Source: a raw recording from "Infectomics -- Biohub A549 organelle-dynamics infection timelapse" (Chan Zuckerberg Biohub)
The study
Live A549 human lung adenocarcinoma cells carrying fluorescent reporters were imaged in 3D over time on Mantis, a correlative label-free and light-sheet microscope, under three conditions: uninfected (well B2), dengue virus MOI 5 (B3) and Zika virus MOI 5 (B4), with 81 fields each. The collection is a general resource on organelle dynamics during infection.

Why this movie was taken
It is one of the Zika fields, not chosen for what it shows, and may be uneventful. Left panel: fluorescence, green = CAAX-mScarlet (plasma membrane), magenta = H2B-IFP (nucleus). Right panel: label-free phase of the same field, one plane. No channel reports which cells are infected. 11 frames, 120 min apart, from 5 h to 25 h after infection (taking the archive's 'hours post perturbation' as the first frame); 0.260 µm per pixel. Fluorescence is a projection that may not span the cells' whole depth, shown with gamma 0.7 and fixed contrast; the brightest parts can saturate. There is no added correction for bleaching, drift or focus. Fields of one well can overlap, so they are not independent replicates.

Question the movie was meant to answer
In a culture given Zika virus, do cell shape, plasma membrane, nuclei or cell number change between 5 and 25 h, and if so, when and in which cells?

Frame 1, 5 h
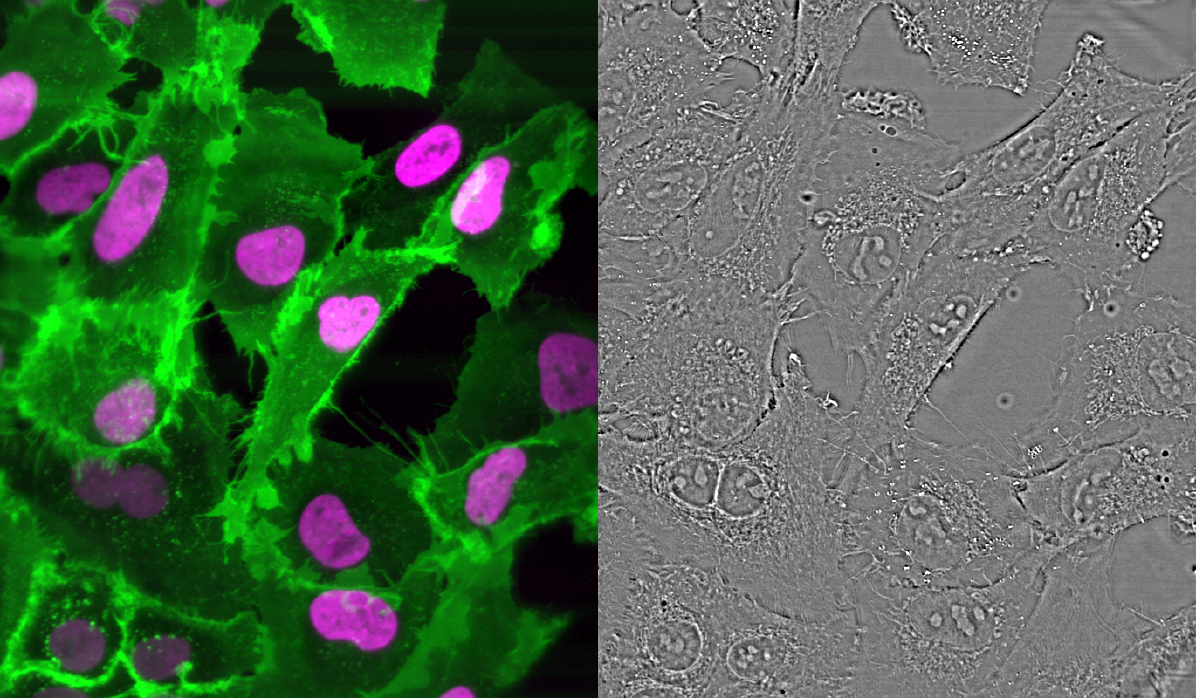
These A549 cells, from an epithelial-type lung tumour line, form an incomplete monolayer that still has open ground to spread into. CAAX-mScarlet is anchored by its lipid tail to the inner face of the plasma membrane, so it reports edges, protrusions and some internal vesicles. H2B-IFP marks chromatin. From other work, Zika enters by endocytosis and copies its RNA on remodelled ER around the nucleus. Neither reporter labels that ER, so the movie can show only downstream effects such as rounding, blebbing, vacuoles, condensed nuclei, blocked division or cell loss.

At 5 h the cells look healthy. They lie flat and adherent, with thin filopodia and probable retraction fibres reaching into the gaps, and CAAX is strongest where membranes fold or neighbours overlap. Nuclei are smooth and oval to indented, with dark nucleolar holes in H2B that match the nucleoli in phase. Granules, probably a mix of lipid droplets, mitochondria and vesicles, cluster around them. One cell at lower left has two nuclei pressed together, possibly from an earlier failed division. I see no clear mitosis or apoptosis.

At MOI 5 most cells were probably exposed, but none can be called infected. Dim H2B in some cells probably reflects expression or depth. This is the early baseline.

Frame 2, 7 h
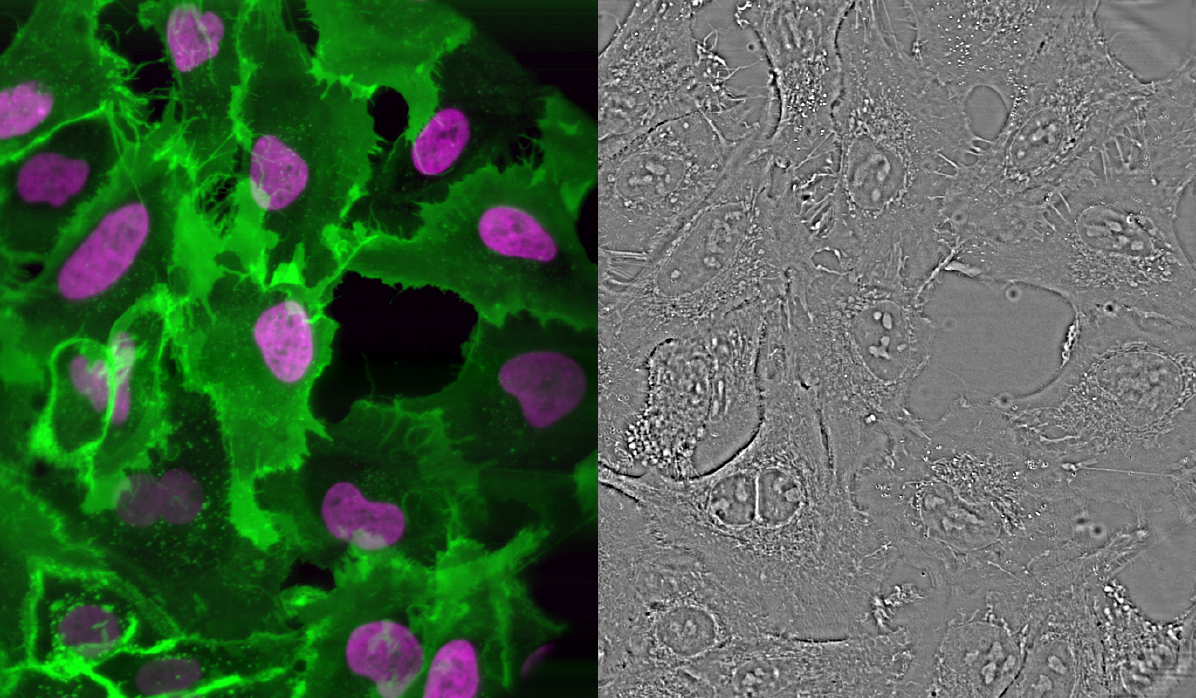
The cells are crawling and remodelling their edges, and the sheet is closing over open ground. The central cell, stretched and taut-edged at 5 h, has broadened and pushed a ruffled lamella into the neighbouring gap. Its nucleus has moved by roughly a nuclear length and lost its cleft, probably because the forces squeezing it changed as the cell spread. The cell above has also spread, leaving only a small hole where there was a wide gap. Tangled CAAX-positive threads between cells at upper left are probably retraction fibres left behind by moving cells.

The exception lies just above the binucleate cell. One flat cell with one nucleus was there at 5 h; now two compact, thick cells with packed granules or vacuoles stand side by side, each with a small, narrow nucleus and a CAAX line between them. The nuclei match in H2B level, and the 5 h nucleus showed no distinct nucleoli in phase, so a division between frames is possible. A nucleus then at the left edge of view is no longer visible there, so a neighbour may instead have crawled in.

The binucleate cell persists. I see no mitotic figure or death, and nothing here is specific to Zika.

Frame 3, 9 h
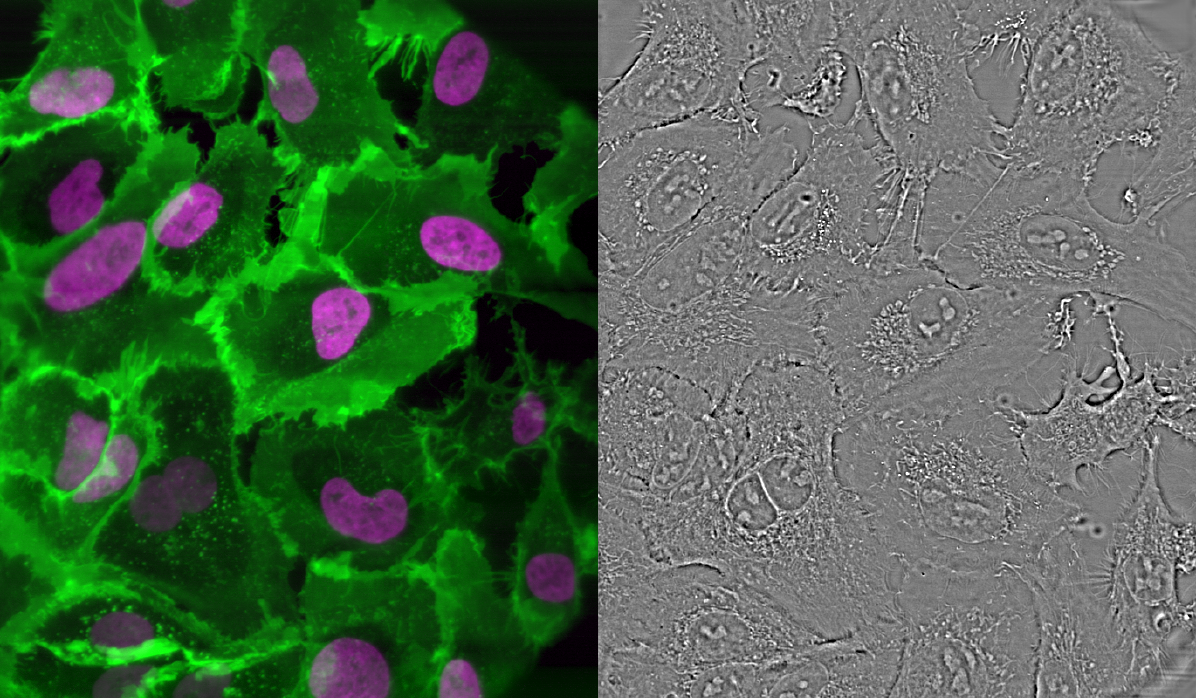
The cells keep migrating vigorously, without any general sign of damage. The central cell's nucleus has moved about 15 µm into the large gap and the cell has spread a broad CAAX-bright lamella across much of it, fringed by ruffles and short filopodia, consistent with actin-driven crawling. Its upper-right neighbour has shifted inward to meet it, their edges overlapping. Small openings appear elsewhere, but open ground has shrunk to a few per cent of the field, so spreading outpaces retraction.

The compact pair above the binucleate cell has spread flat again, its two nuclei broader but still pressed against one CAAX line. That recovery argues against early death, whether they are new daughters or colliding neighbours; it does not tell us whether either is infected.

At the right, the broad cell with a large nucleus has contracted into a thin body with branching, retracted processes and a much smaller nuclear outline. A second narrow cell lies below it; the rim of a nucleus was already visible there at the edge of view at 7 h, so arrival from outside is likelier than division.

The binucleate cell persists, and no nucleus looks clearly apoptotic.

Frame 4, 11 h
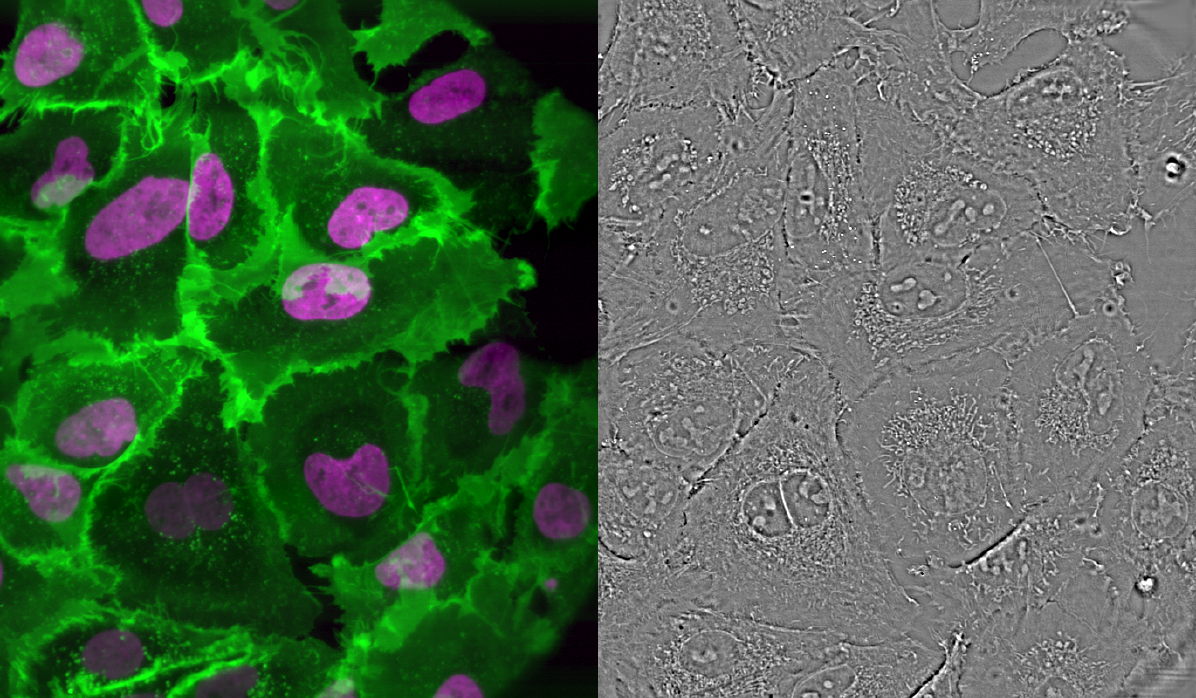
The cells are still crawling, and now they are packing into one another rather than only filling gaps. The upper-right neighbour has moved inward, its nucleus by about a nuclear length, and spread over the ground that separated it from the cell to its left. The central cell's nucleus is now partly overlaid by a sharply edged CAAX-bright sheet, probably that neighbour's lamella; the projection cannot say whether it passes above or below. Further left, two cells meet along a taut, straight border and one nucleus has narrowed, consistent with lateral compression. Below them, the compact pair has drawn apart, each cell with its own well-spread nucleus.

The flat, bent-nucleus cell beside the binucleate one may be preparing to divide. Its nucleoli, distinct in phase at 9 h, have faded into an even grain, as happens when nucleoli disassemble before mitosis, though its H2B is not visibly condensed and focus could contribute.

At the right, the thin, branched cell is gone and a well-spread cell with a larger, bent nucleus lies nearby, probably the same cell respread.

A small H2B-positive body beside a refractile particle near the right edge may be an apoptotic fragment of unknown source. The binucleate cell persists, and I see no widespread cytopathic change.

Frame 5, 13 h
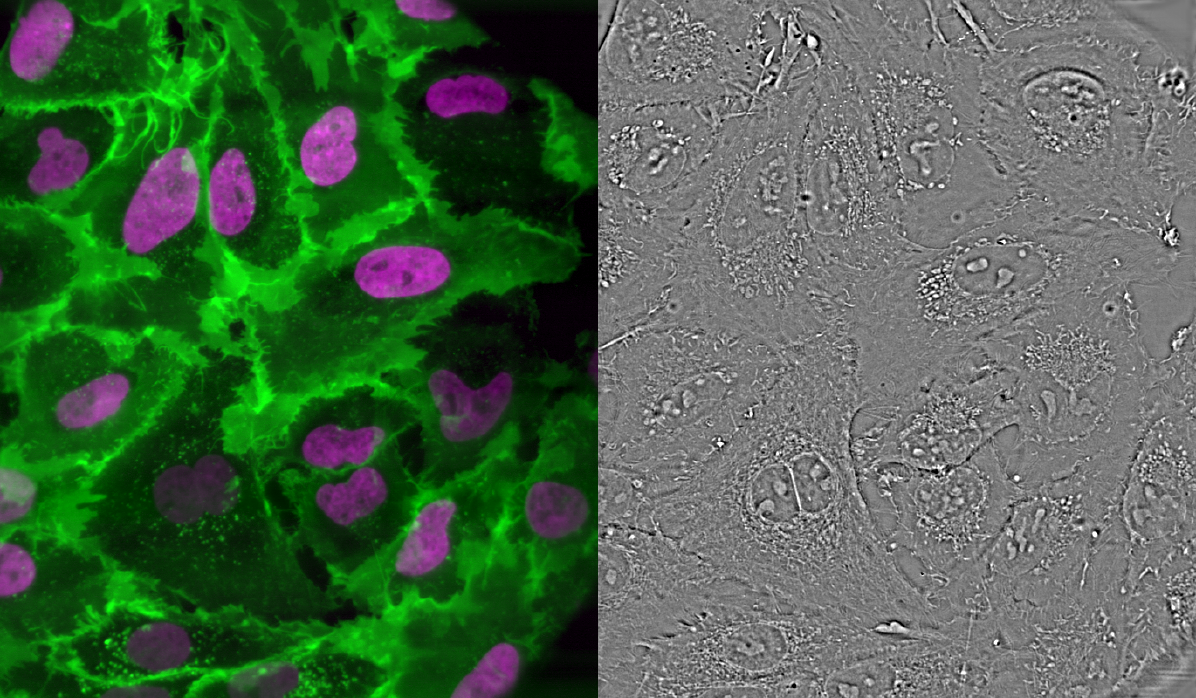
The cell beside the binucleate one has very probably divided, the best sign of proliferation so far. At 11 h it was one flat cell with a single bent nucleus of about 340 µm² whose nucleoli had faded; now two nuclei, each about half that area and holding about half its H2B, lie close together in compact cells separated by a clear border in phase, while neighbouring nuclei can still be accounted for. Both carry many small round nucleoli, as nuclei do when nucleoli re-form in early G1. Narrow gaps around the pair fit daughters that rounded up and have not fully respread. Mitosis itself fell between frames. The smooth, decondensed chromatin argues against apoptosis. Division shows that this cell could complete the cycle, not that it escaped infection.

Above, the central cell and its upper-right neighbour have moved apart. Their nuclei shifted in different directions and the CAAX-bright sheet over the central nucleus is gone, so that overlap was transient. The two tightly apposed cells to the left remain side by side, one nucleus reoriented along their border.

The binucleate cell persists, and no general cytopathic change is visible.

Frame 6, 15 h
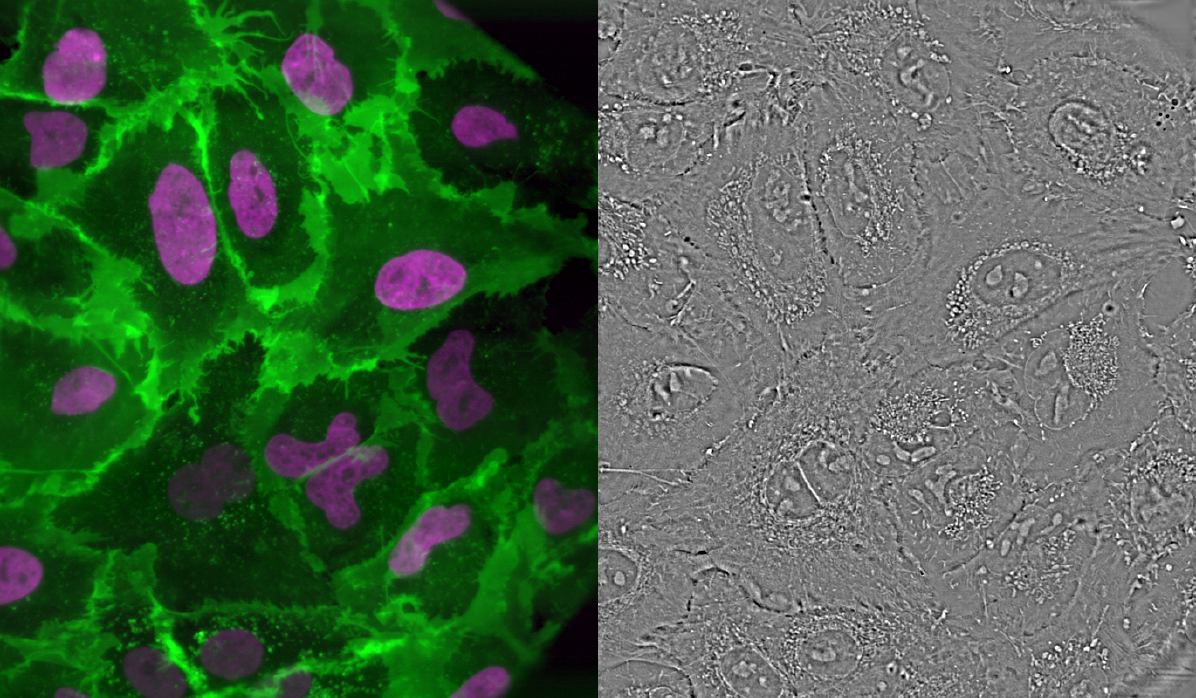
The probable daughter cells have respread, which fits the division I inferred at 13 h. The gaps around them have closed, and both nuclei are broader and deeply lobed, pressed together with a thin CAAX line still crossing between them, so they look like two cells, not one fused cell. Granules crowd into the nuclear hollows, as they do beside the bent nucleus of the cell to the right. Organelles gathered around the centrosome probably indent these nuclei. In other Zika studies, a cytoskeleton-caged replication compartment also makes nuclei kidney-shaped, but bent nuclei were present here earlier, so shape alone cannot diagnose infection.

Above, the upper-right neighbour has retreated by about a nuclear length, and the central cell appears to have spread over much of the vacated ground. The two tightly apposed cells have lengthened their shared border, and the left nucleus has rotated alongside it, consistent with sustained contact and lateral compression.

The binucleate cell persists; I see no clear death or vacuolation.

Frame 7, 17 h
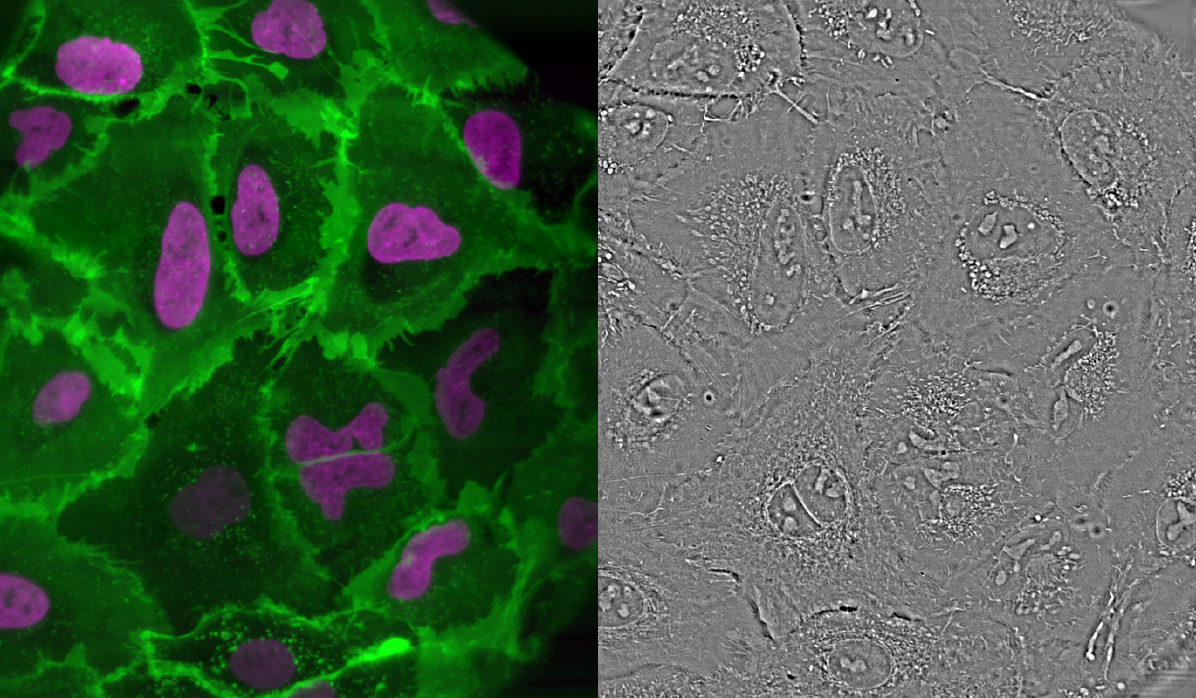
The two tightly apposed cells are now pulling partly apart. Small openings have appeared in their shared border, and the left nucleus has slid lengthwise past its neighbour, so the contact I called sustained at 15 h is loosening. Uneven traction by crawling cells probably opens such gaps where adhesion is weakest. Thin CAAX-positive threads still bridge the junction below them, consistent with retraction fibres or strained contacts.

The central cell has moved up alongside them, its nucleus shifting by roughly half its length or more and gaining a cleft. Its lower margin has withdrawn from part of the ground above the bent-nucleus cell. That bent nucleus has narrowed into a tighter crescent around its granule cluster. This could reflect organelle crowding, mechanical squeezing or a growing viral replication compartment, and these reporters cannot separate them.

The probable daughters remain spread, with CAAX still running between their nuclei. The binucleate cell persists, and I see no clear death, new division or vacuolation.

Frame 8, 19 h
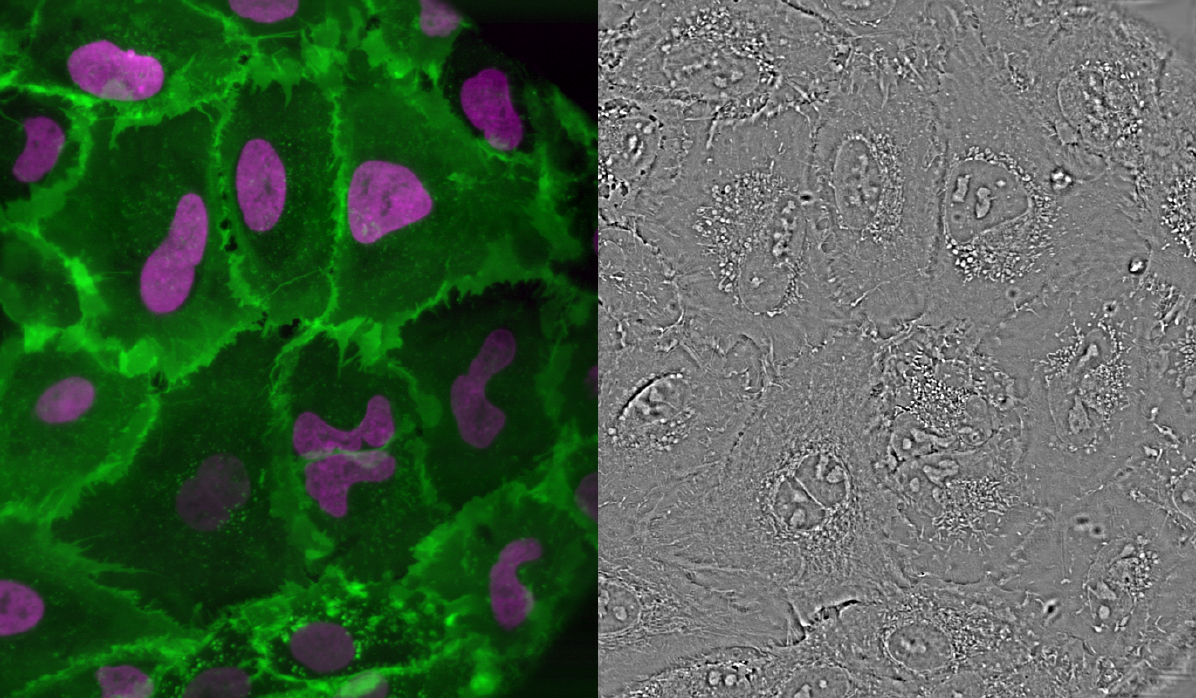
The contact between the central cell and the left-hand pair has tightened into a junction. At 17 h their lamellae met in a broad, ruffled CAAX-bright band; now it is a narrow, finely serrated line with the central nucleus drawn up beside it, smoother and without its cleft. The threads below have mostly resolved into a corner where cells meet. Overlapping ruffles have retracted; whether adhesions strengthened there cannot be seen. The pair's own border still has small holes, and its left nucleus has pinched at the waist beside a granule cluster.

Near the bottom, the lower-right cell's curved nucleus has moved about a nuclear length toward former open ground. The bottom cell shows coarser CAAX-positive puncta, probably endosomes or macropinosomes; stress or infection could contribute, but it had puncta already.

The bent nucleus to the right of the daughters is hollowing further: its notch has grown from about 50 to 60 µm² since 17 h, while granules have spread around the nucleus and a smoother zone now sits in the hollow. In Zika-infected human cells a compartment built around the centrosome makes the adjoining nucleus bean-shaped (PMC8699624), so that is possible here, but a centrosome-centred organelle cluster would look similar. The probable daughters and binucleate cell persist, with no clear death.

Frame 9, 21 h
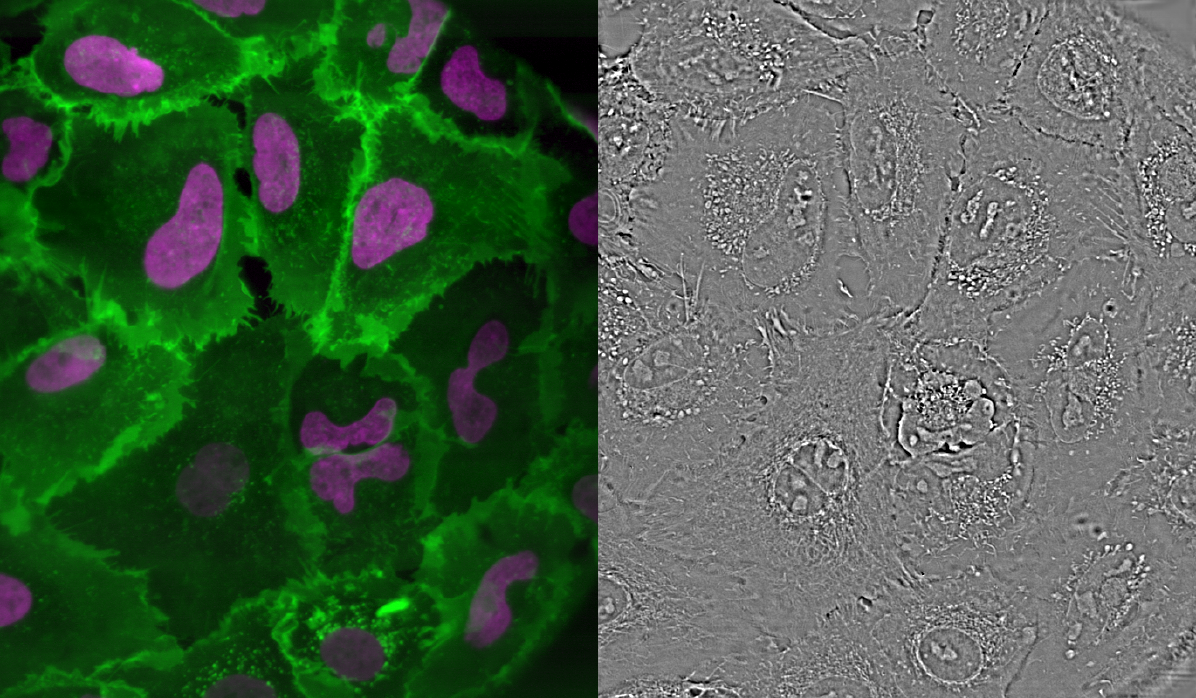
The left-hand pair is separating further: the small holes in its shared border have grown into open slits, and a larger gap has opened at the corner below. The right-hand nucleus of the pair has shifted upward and away, while the left nucleus has lost its waist and broadened, as if squeezing has eased. Contractile pull probably exceeds adhesion here. The border with the central cell holds, though its upper part is ruffled again.

The upper probable daughter has thickened around its nucleus. A high-contrast phase edge now follows the outer curve of the nucleus and encloses the granules, with round, vacuole-like bodies at its ends, while the cell's CAAX-lined margin is still spread about as widely as before. This looks like heaping up of the cell centre rather than detachment. Its chromatin remains uncondensed. Early viral injury is possible, but other compact, granular cells here spread out again. The bent nucleus to its right has narrowed at the middle.

At the top, a nucleus with a small separate H2B body, perhaps a micronucleus, has entered view. The bottom cell's CAAX puncta are gathered nearer its nucleus beside a bright membrane fold or aggregate. I see no clear death or general cytopathic change.

